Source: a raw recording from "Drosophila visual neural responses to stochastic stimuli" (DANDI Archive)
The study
The authors image neurons of the motion-detection circuit in the optic lobe of living fruit flies viewing visual stimuli. They alter ion channel expression in single cell types and ask how the timing of excitatory and inhibitory inputs relates to the speed tuning of the direction-selective T4 (light edges) and T5 (dark edges) cells.

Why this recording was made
It is one of many, from flies with different manipulations and genetic controls; nobody chose it for what it shows, and it may be uneventful. This female overexpresses the potassium channel slowpoke in Mi1, an excitatory input to T4. T4 and T5 carry GCaMP6f, which brightens as calcium rises. Two-photon imaging, 930 nm. Left: fluorescence, fixed contrast. Right: dF/F against each pixel's 25th percentile in the clip, black -36.0%, white +321.8%, dim pixels damped. The clip covers 0 to 59.69 s (195 frames, each averaging 4 raw frames), the first 780 of 12762 raw frames; times assume the stated 13 Hz. What was shown when is not stored. Scale and orientation are unknown. Stored frames appear already motion-corrected, so black margins and jumps can occur; horizontal stripes or uniform flicker are probably stray stimulus light. No structures are labelled.

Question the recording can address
Does calcium in the imaged T4 and T5 neurons change during this minute, and if so where and when?

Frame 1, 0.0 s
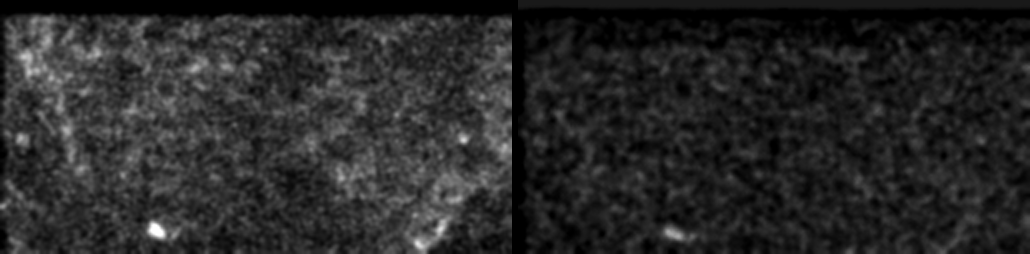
T4 and T5 neurons compute local motion direction in the fly's optic lobe: T4 dendrites in the medulla respond to moving light edges, T5 dendrites in the lobula to dark ones. In other work, each cell combines excitatory and inhibitory inputs arriving with different delays from neighbouring points in space, so depolarization and calcium entry are largest for one direction. Both types send axons to the lobula plate, sorted into four layers by preferred direction. Mi1 is a main excitatory input to T4 but not a major one to T5. Slowpoke is a calcium- and voltage-gated potassium channel, so extra copies should repolarize Mi1 sooner and may shift the timing of T4's excitation and its speed tuning; this clip alone, without a control or stimulus record, cannot test that.

Most of the imaged T4/T5 processes now sit near resting calcium: GCaMP6f fluorescence is dim and grainy across the neuropil, and dF/F is low nearly everywhere. The brighter strands along two flanks are probably axon bundles or denser terminals, since their dF/F is barely raised. One compact spot is both bright and clearly above its own baseline, suggesting a locally active terminal or neurite, although slight tissue displacement could also raise it.

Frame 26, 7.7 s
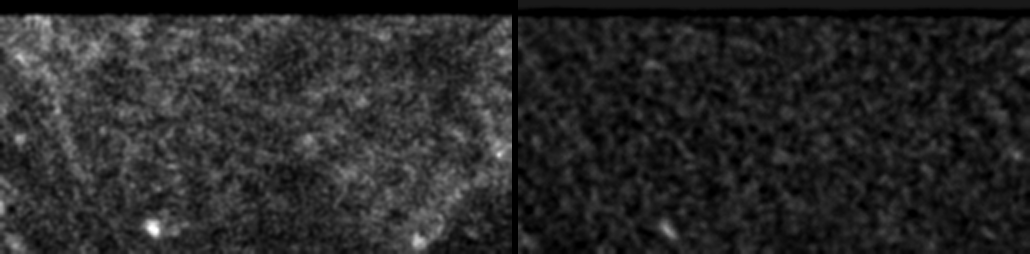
T4 and T5 neurons stay near resting calcium through these eight seconds: no patch or band of the neuropil rises above the grain and holds, and the flanking strands keep their brightness apart from flicker. Because GCaMP6f follows calcium within a fraction of a second, a strong, sustained response should have shown; small voltage changes or inhibition below the threshold for calcium entry could pass unseen. The simplest guess is that little effective motion is reaching these cells' receptive fields. Weakened Mi1 drive alone would be a poor explanation, since any T5 processes here, which do not depend mainly on Mi1, are quiet too.

The compact spot now looks less like the locally active terminal suggested earlier: it stays bright throughout, while its dF/F fades and returns as a thin streak along one edge, as expected if tissue shifts move a steadily bright structure across fixed pixels. It may simply hold more indicator or steady calcium.

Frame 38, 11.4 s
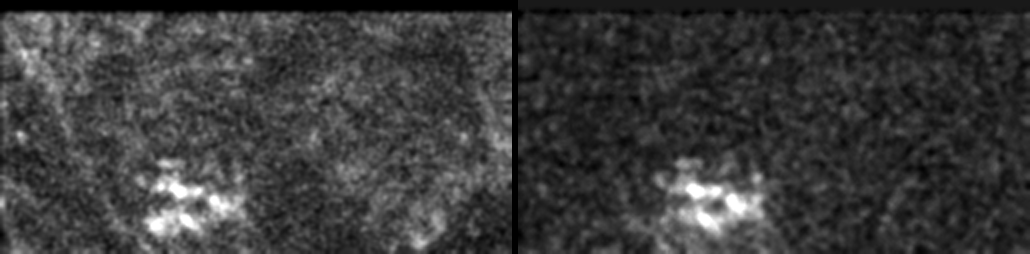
A small group of T4 and/or T5 processes has just been strongly excited: calcium floods a patch of neuropil beside the steady bright spot, at baseline at 10.8 s, faintly up at 11.1 s and near the top of the dF/F scale in its brightest parts by 11.4 s. Tissue shift cannot explain it, because many new puncta appear while the flanking strands hold their place and no other patch lights up.

The separate bright puncta are probably axonal boutons or neurite segments of several neighbouring cells, filled by calcium entering through voltage-gated channels. T4/T5 arbors are arranged retinotopically, so such a compact patch would fit an edge moving through one small region of visual space in these cells' preferred direction. A uniform background has also climbed since about 8.5 s, as much in the dark area outside the tissue as within it, so it is probably stray light from a brightening screen. That fits a light edge and favours T4, though the stimulus is not recorded and T5 is not excluded. If these are T4 processes, Mi1 manipulation has not abolished their drive. The steady spot remains at the patch's margin with less dF/F than its new neighbours, supporting a high resting brightness.

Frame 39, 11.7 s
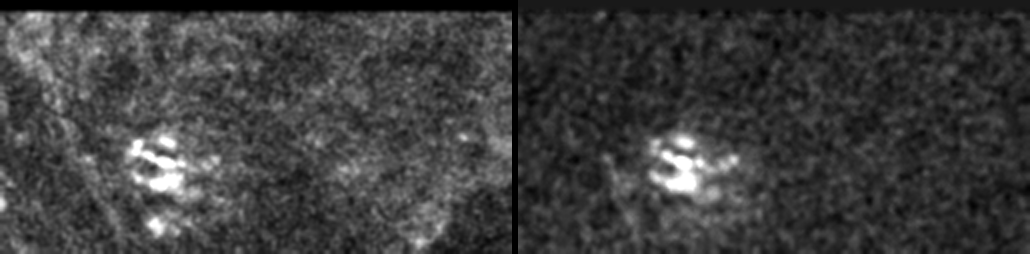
The excitation is travelling through the T4/T5 neuropil: within 0.3 s, calcium has risen in a neighbouring set of processes farther from the steady bright spot, toward the nearer flanking strand. Processes that were only weakly active on that side are now among the strongest, while those active first have dropped to a faint haze. The steady spot keeps its place, so tissue drift cannot carry the patch this far. A thin fibre running past the spot on the strand side has brightened without any sideways shift of the tissue, so calcium may be rising in the axon or cell-body fibre of driven cells, although one fibre alone cannot exclude a focus change.

Successive neurons are probably recruited as an edge crosses neighbouring points of visual space, because T4/T5 arbors preserve the retinotopic map. This orderly progression makes spontaneous activity less likely. The fast fading suggests that each cell is driven only briefly, with calcium then pumped out and GCaMP6f releasing what it bound. The background light is still rising, which favours T4 responding to a light edge without proving it.

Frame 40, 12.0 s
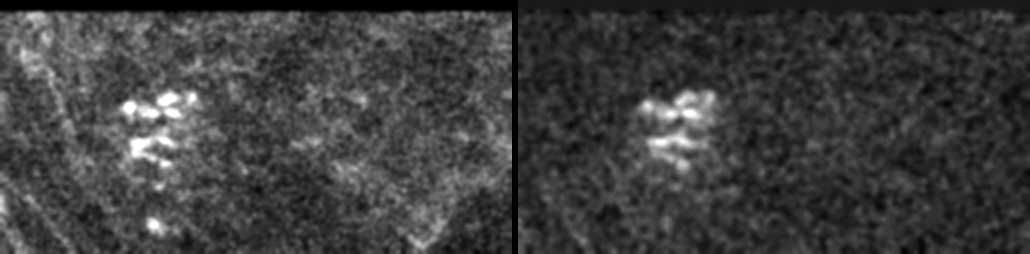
The excitation keeps travelling the same way through the T4/T5 neuropil. In 0.3 s, calcium has risen in a new row of puncta still farther from the steady bright spot, while the group nearest that spot, among the brightest at 11.7 s, has sunk to a faint haze. Activity persists in the band between, where newly driven and fading neurites probably overlap. A third step in one direction strengthens the idea of an edge or small object crossing neighbouring receptive fields.

The active patch stays compact, so few cells are driven at once, and fewer puncta now reach the top of the dF/F scale. That could mean weaker drive, or a frame catching cells still rising and others already clearing calcium. In the flank, the fibre beside the spot is dimming while a parallel fibre farther out brightens. Neither has moved sideways and the tissue is in register, so the change is probably successive axons or cell-body fibres filling with calcium rather than strands changing position; a small focus change is not excluded.

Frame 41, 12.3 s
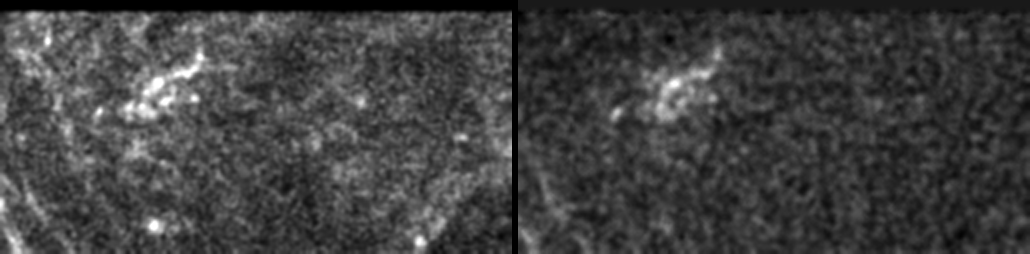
The wave of excitation takes a fourth step in the same direction through the T4/T5 neuropil, but it is now weaker. Calcium has newly risen in a thin, beaded process slanting away from the steady bright spot, and in an isolated punctum toward the nearer flanking strand. The band nearest the spot, strong at 12.0 s, has sunk into haze, and the row beyond it has dimmed to scattered puncta.

The beaded process is probably a neurite with varicosities, or several boutons in line; one plane cannot separate these. Only its brightest bead still stands out strongly, so the weakening suggested at 12.0 s now looks more real. The edge may be leaving these cells' receptive fields, or the next cells may lie partly outside the imaging plane. In the flank, the outer fibre has brightened further while the one beside the spot stays dim. Both keep their positions and the field is in register, which favours calcium rising in the axons or cell-body fibres of successive cells over a tissue shift. The rest of the neuropil shows no local response.

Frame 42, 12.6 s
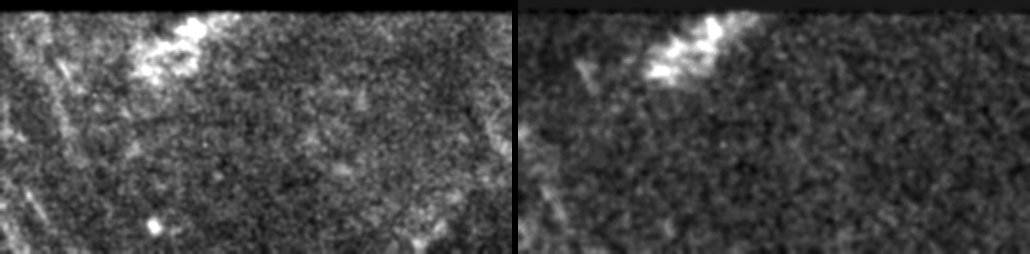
The travelling excitation takes a fifth step in the same direction and strengthens sharply. In 0.3 s, calcium has flooded a broad, slanting band of T4/T5 processes beyond the beaded neurite, and several clumps now saturate the dF/F scale, so their true peaks may be higher. The far part of the 12.3 s group lies within the new band, while the part nearest the steady spot has returned almost to baseline. My suggestion at 12.3 s that the edge was leaving these receptive fields was therefore wrong; the dip was probably a gap between successive groups of driven cells, or a stretch where few labelled arbors lay in the plane.

The merged clumps probably mean that several neighbouring cells are driven nearly together. The steady spot has not moved, so drift cannot explain this advance. The outer fibre in the nearer flank has brightened again without moving, and a short streak has appeared by the strand itself, so calcium is probably rising in axons or cell-body fibres as well as in the arbors. The band now touches the edge of the imaged field, so any further spread may go unseen.

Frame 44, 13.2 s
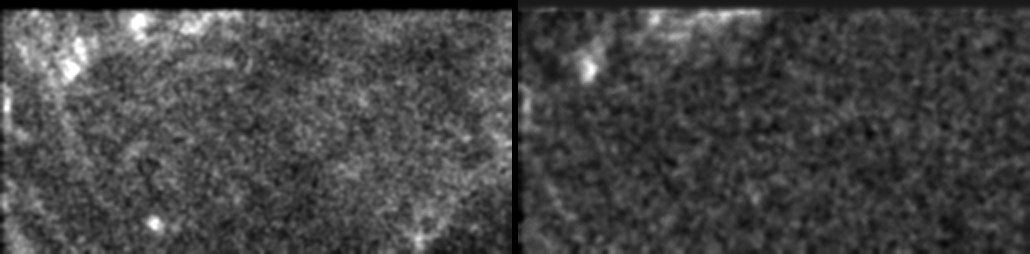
The travelling excitation is leaving the imaged field. At 12.9 s calcium still saturated the scale in processes along the field's edge, while the rest of the 12.6 s band had faded to haze; by 13.2 s only a weaker rim remains there. This looks like a sixth step in the same direction, with the next cells probably lying out of view, so the loss need not mean that the stimulus ended.

A second, separate group of processes beside the nearer flanking strand has become active, rising by 12.9 s and still strong now as two adjoining clumps. The streak by the strand at 12.6 s was probably the start of this rise. These could be axons or terminals of the driven cells, or of others with receptive fields nearby. The outer flank fibre that peaked at 12.6 s is fading in place, so activity in the flank has passed from the fibre beside the spot to this one and then to the strand clumps, keeping step with the wave. Such an order is hard to obtain from a focus shift. The rest of the neuropil shows no local response.

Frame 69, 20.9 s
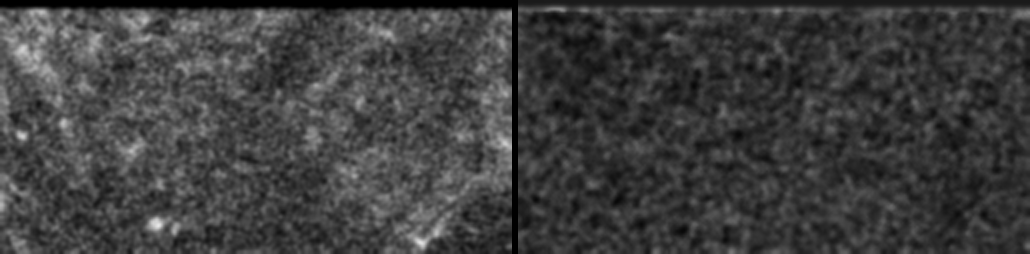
The T4/T5 neurons have returned to rest. By 14.5 s calcium had fallen to baseline both in the processes at the field's edge and in the clumps beside the nearer flanking strand, and no new patch stands out from the grain through 20.9 s. The strand is still visible where the clumps lay, so the fall reflects calcium clearance more than loss of focus. The thin line of dF/F now along the border is a motion-correction margin.

Both groups fell silent within the same 1.3 s, which fits one brief event of between two and three seconds. The whole field nevertheless stays about 40% above its baseline in dF/F until roughly 20 s. The dark area outside the tissue rises by a similar amount, so this is probably stray light from a steadily bright screen rather than resting calcium. These cells therefore seem to fire only while an edge moves, and a lit but unchanging scene does not drive them. Local responses lasting a fraction of a second could have been missed. The light has just begun to fall again. The steady spot remains bright with almost no dF/F, again supporting a high resting brightness.

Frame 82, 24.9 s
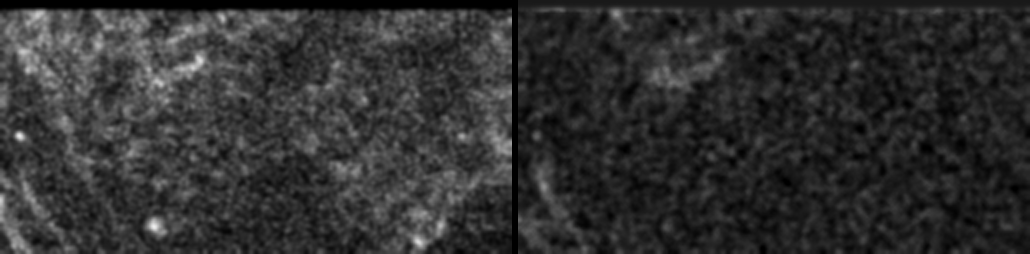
A second, weaker wave of excitation has crossed the T4/T5 neuropil, along much the same course as the first. After rest through 22.8 s, calcium rose faintly beside the steady bright spot from 23.1 s and in a cluster of puncta there by 23.7 s. It then advanced as a dim haze, and a slanting band of processes near the field's edge is now moderately active.

The two starts are about 12 s apart, and each wave took about 1.2 s from its bright cluster to the band. Such a match makes spontaneous activity unlikely. The background light, which rose during the first wave, has been falling since about 20.5 s, so this is probably a dark edge moving the same way. T5 would then be the better candidate here, as T4 was for the first wave. The lower dF/F could mean that the plane holds fewer T5 processes or that dark edges drive them less strongly, although adaptation and sparse sampling of a brief peak remain possible.

A curved fibre on the nearer flank brightened at 24.3 s, and the outer fibre that peaked late in the first wave is bright again now, at the same position and the same stage. Axonal calcium is therefore more likely than a focus shift.

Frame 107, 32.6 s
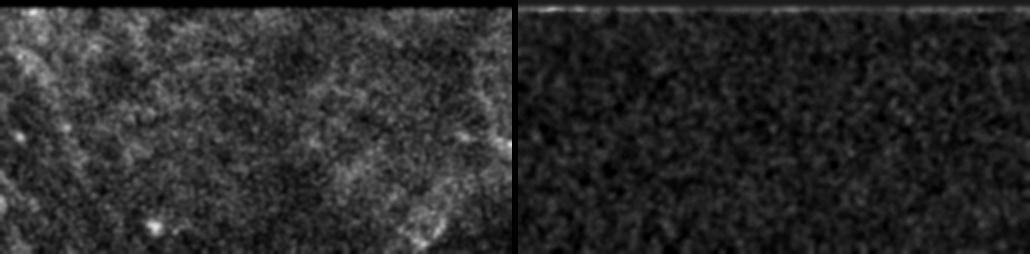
The T4/T5 neurons have gone back to rest after the second wave. Calcium in the slanting band near the field's edge had cleared by about 25.5 s, and no patch rises above the grain and persists through 32.6 s. The second response therefore ended about as promptly as the first, with no sustained tail or rebound, which again fits cells driven only while a stimulus crosses their receptive fields. The background light finished falling at about 26.5 s and has stayed low since, so the screen is probably dark and unchanging, and the silence needs no failure of the cells. If the roughly 12 s spacing is a real repeat, the next wave would be due near 35 s, so this silence does not yet test it.

The signal in the outer flank fibre faded more slowly than the band, lasting until about 26 s, but it too is gone. Its disappearance along with the wave fits axonal calcium cleared a little later than in the arbors, though small changes in the fibres' sharpness mean that some effect of focus cannot be excluded.

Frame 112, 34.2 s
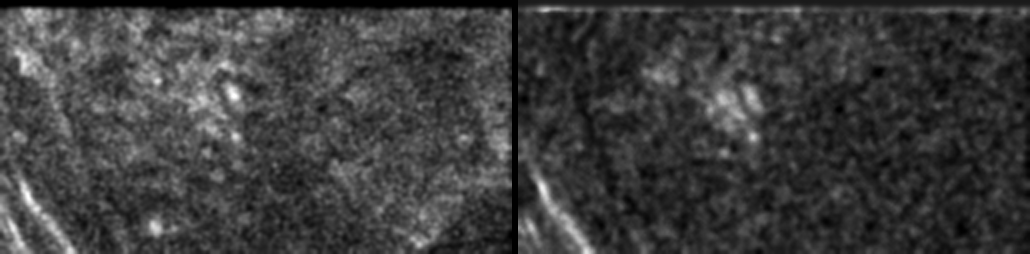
A third wave of excitation is crossing the T4/T5 neuropil, apparently in reverse. Calcium rose first beside the nearer flanking strand and faintly near the edge of the imaged field (33.2-33.5 s), then strongly in a band at that edge (33.8 s). By 34.2 s the band has faded and a compact group of puncta farther inside, toward the side of the steady spot, is active. The first wave ended at this edge and strand.

An edge crossing the same visual region the opposite way is the likely cause. The background light has been rising again since about 32.8 s, some 24 s after its first rise began, so this is probably a light edge and T4 the better candidate. Intermingled subtypes preferring opposite directions could respond to each pass, as could weakly direction-selective cells; one plane cannot tell. The onset came 10 s or so after the second wave's, but an edge entering from the other side would reach these receptive fields at a different time, so a stimulus changing every 12 s remains likely.

The outer flank fibre has its strongest dF/F so far, early in this wave, whereas it peaked late in the first. It keeps its position while the order reverses, which favours axonal calcium over a focus change.

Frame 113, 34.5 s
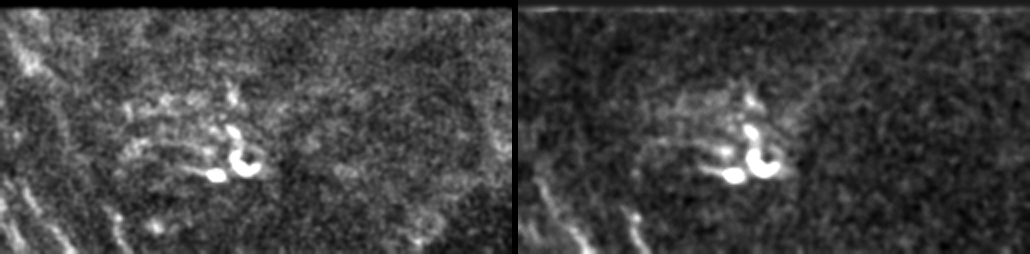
The reversed wave of excitation takes another step inward through the T4/T5 neuropil and becomes much stronger. Within 0.3 s calcium has saturated the dF/F scale in a hooked process and in a bouton-like swelling with a thin neurite running into it, while the group active at 34.2 s has mostly faded to haze. These lie farther from the edge of the imaged field, on the side of the steady spot, which supports motion opposite to the first wave.

The continuous outlines suggest a few strongly driven neurites or terminals, perhaps of a single cell, rather than many scattered boutons. Bright structures coming into focus could contribute, but the steady spot holds its place without raised dF/F, and the ordered advance favours calcium entry.

In the nearer flank, the outer fibre has begun to dim and the fibre beside the steady spot has brightened. In the first wave these two fibres lit in the opposite order, so they mirror the reversal in the arbors. Sequential calcium in axons or cell-body fibres arranged by receptive field explains this better than a focus shift would.

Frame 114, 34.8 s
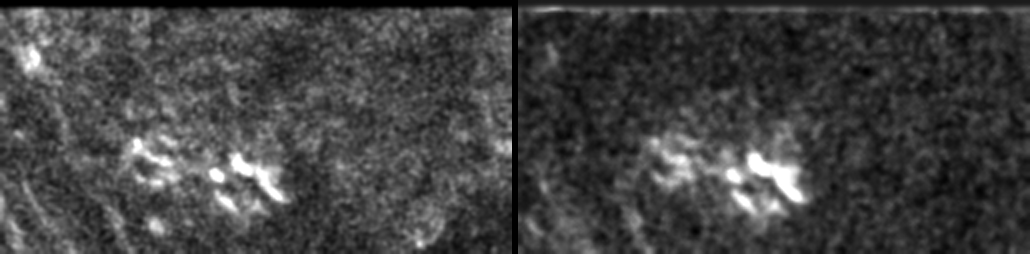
The reversed wave of excitation advances again, still away from the edge of the imaged field, and stays strong. In 0.3 s calcium has left the hook's upper limb and the punctum beyond it. A thick slanting process extending inward from the hook's lower part now saturates the dF/F scale, and a new elongated neurite lights up inside the bouton-like swelling, which persists but is smaller. This partial overlap, with the near side fading as the far side fills, probably reflects successive neighbouring cells, so my suggestion of perhaps a single cell now looks less likely.

A second cluster of puncta, between this group and the nearer flanking strand, has risen more moderately. An edge long enough to cross several receptive fields at once could drive both groups, though unequal drive or sampling by the plane could explain their difference.

The outer flank fibre has lost most of its dF/F without moving, as expected if calcium is clearing there once the wave has passed. At the head of the strand a compact body has meanwhile brightened, well behind the active arbors. The steady spot holds its place without raised dF/F.

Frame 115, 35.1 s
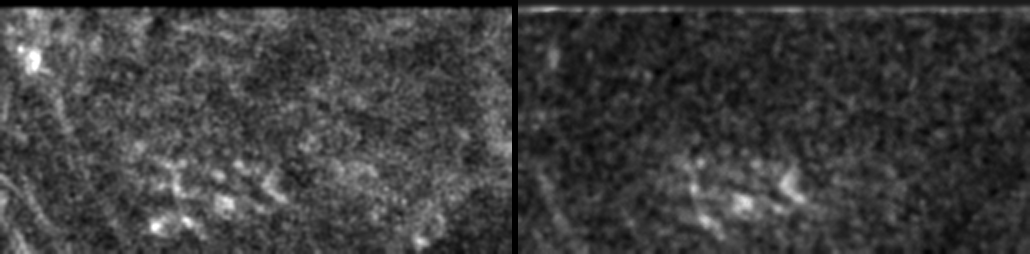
The third wave is weakening while its strand-side part takes another step inward. In 0.3 s calcium has fallen from saturation in the thick slanting process, leaving a moderate signal toward its inner end, and the bouton-like swelling has sunk to haze. The elongated neurite inside it persists as a dimmer, rounder patch. The second cluster has largely cleared, and a thin beaded process now runs inward from where it lay, ending beside a steadily bright spot that itself shows little dF/F.

The edge has probably passed the strongly driven cells and now reaches neighbours near where the first wave began, which supports reversed travel along the same map. Calcium clearance after brief drive would explain the dimming, and the new cells may be weakly driven or only partly in the plane. The fine texture and strand fibres have also changed, so a small focus shift could exaggerate the loss and reshape the surviving patch. Most of the neuropil remains at rest.

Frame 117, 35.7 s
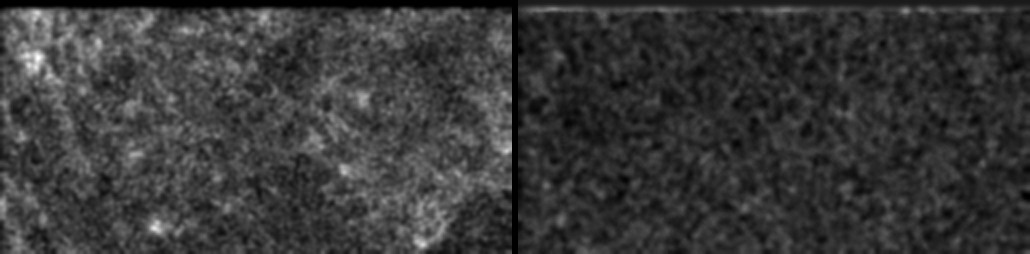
The third wave is over in the neuropil, and the T4/T5 arbors are back near resting calcium. Most of the fall came in the first 0.3 s: by 35.4 s the beaded process, the rounded patch and the slanting process had all sunk into a faint haze, and by 35.7 s that too was lost in the grain. The strand fibres and the steady spot beside the beaded process were still distinct at 35.4 s, so this drop mainly reflects the end of calcium entry and rapid clearance.

A faint patch at 35.4 s, on the side of the group away from the beaded process, may be a weak last recruitment, but it is too brief and dim to count as another step. The wave lasted about two seconds, and the arbors show no sustained tail, as expected if each cell is driven only while an edge crosses its receptive field.

One structure does outlast it. The compact body at the head of the nearer strand, bright since 34.8 s, shows a hollow, ring-like outline at 35.4 s and is still well above its usual brightness now. It could be a cell body with indicator excluded from the nucleus, since T4 cell bodies lie in the lobula plate cortex (PMC6797552), where calcium would clear more slowly; its identity is a guess.

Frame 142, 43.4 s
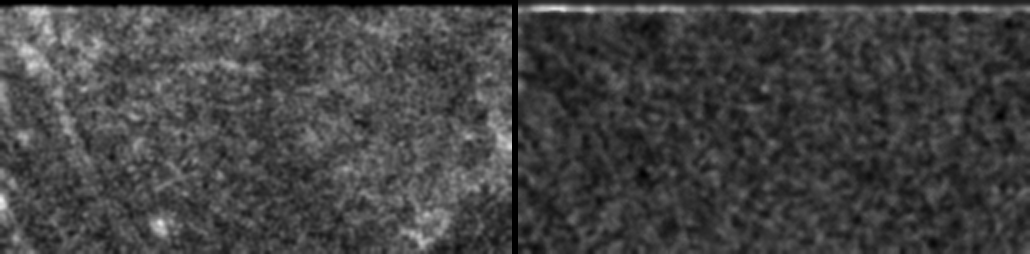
The T4/T5 neurons stay near resting calcium for the nearly eight seconds after the third wave. No patch rises above the grain and persists, either along the paths of the earlier waves or elsewhere in the neuropil. The compact body at the head of the strand fades to its usual brightness by about 38 s, so its decay took some three seconds, much longer than in the arbors. A wave of about two seconds should have been caught, but a weak response confined to one or two cells for a fraction of a second could have been missed.

The cells that responded so strongly are therefore silent between events, with no late rebound, which fits brief, stimulus-locked drive better than ongoing spontaneous firing. The background light went on rising until about 38 s and then held steady. The edge had probably moved on to other parts of visual space and then left a bright, unchanging screen, so nothing was moving through these receptive fields. The uniform lift in dF/F is mostly this light rather than calcium. Earlier pauses lasted roughly eight to nine seconds, so this one is not yet unusual and says nothing new about timing.

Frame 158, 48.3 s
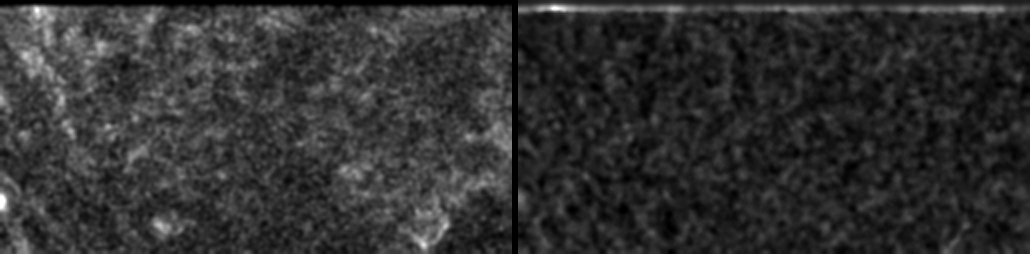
The T4/T5 neurons are at rest again after a fourth, weaker wave of excitation. At 46.2 s calcium rose faintly beside the nearer flanking strand. At 46.5 s a column of puncta lit up farther inside, one of them close to the top of the dF/F scale, and by 46.8 s they had dimmed to a hazy patch with one brighter punctum. At 47.1 s a faint haze lay still farther from the strand, toward the far side of the steady spot, and it was gone by 47.7 s.

This is the inward order of the third wave, at lower strength and with fewer processes, and it comes about 13 s after that wave began. The background light has been falling since about 44.6 s, whereas it rose during the third wave. A dark edge moving the same way as the third wave's light edge is the likely cause, which makes T5 the better candidate, though the stimulus is not recorded.

The outer flank fibre brightened at 46.5-46.8 s, at the same position as in the earlier waves. Its repeated link to them favours axonal calcium, although a thin curved deficit in dF/F beside the patch at 46.8 s suggests that a small focus shift also occurred.

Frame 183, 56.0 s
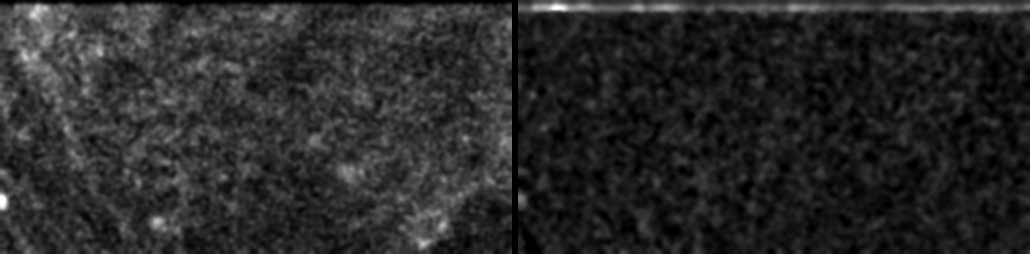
The T4/T5 neurons remain near resting calcium from 48.3 to 56.0 s: no patch of neuropil rises above the grain and persists, and the paths of the earlier waves stay dark in dF/F. The flanking fibres and compact bright spots keep roughly their places with only small changes in sharpness, so a large loss of focus is unlikely to be hiding the active region. A response lasting well under a second could still have been missed.

These cells have now been quiet for about eight to nine seconds since the fourth wave, much like the pauses after each of the others. The background light finished falling at about 49.5 s and has been low and steady since, as it was between the second and third waves. The silence therefore fits a dark, unchanging screen and a regularly alternating stimulus, with light and dark edges about 12 s apart, rather than reduced responsiveness. It cannot be attributed to slowpoke in Mi1.

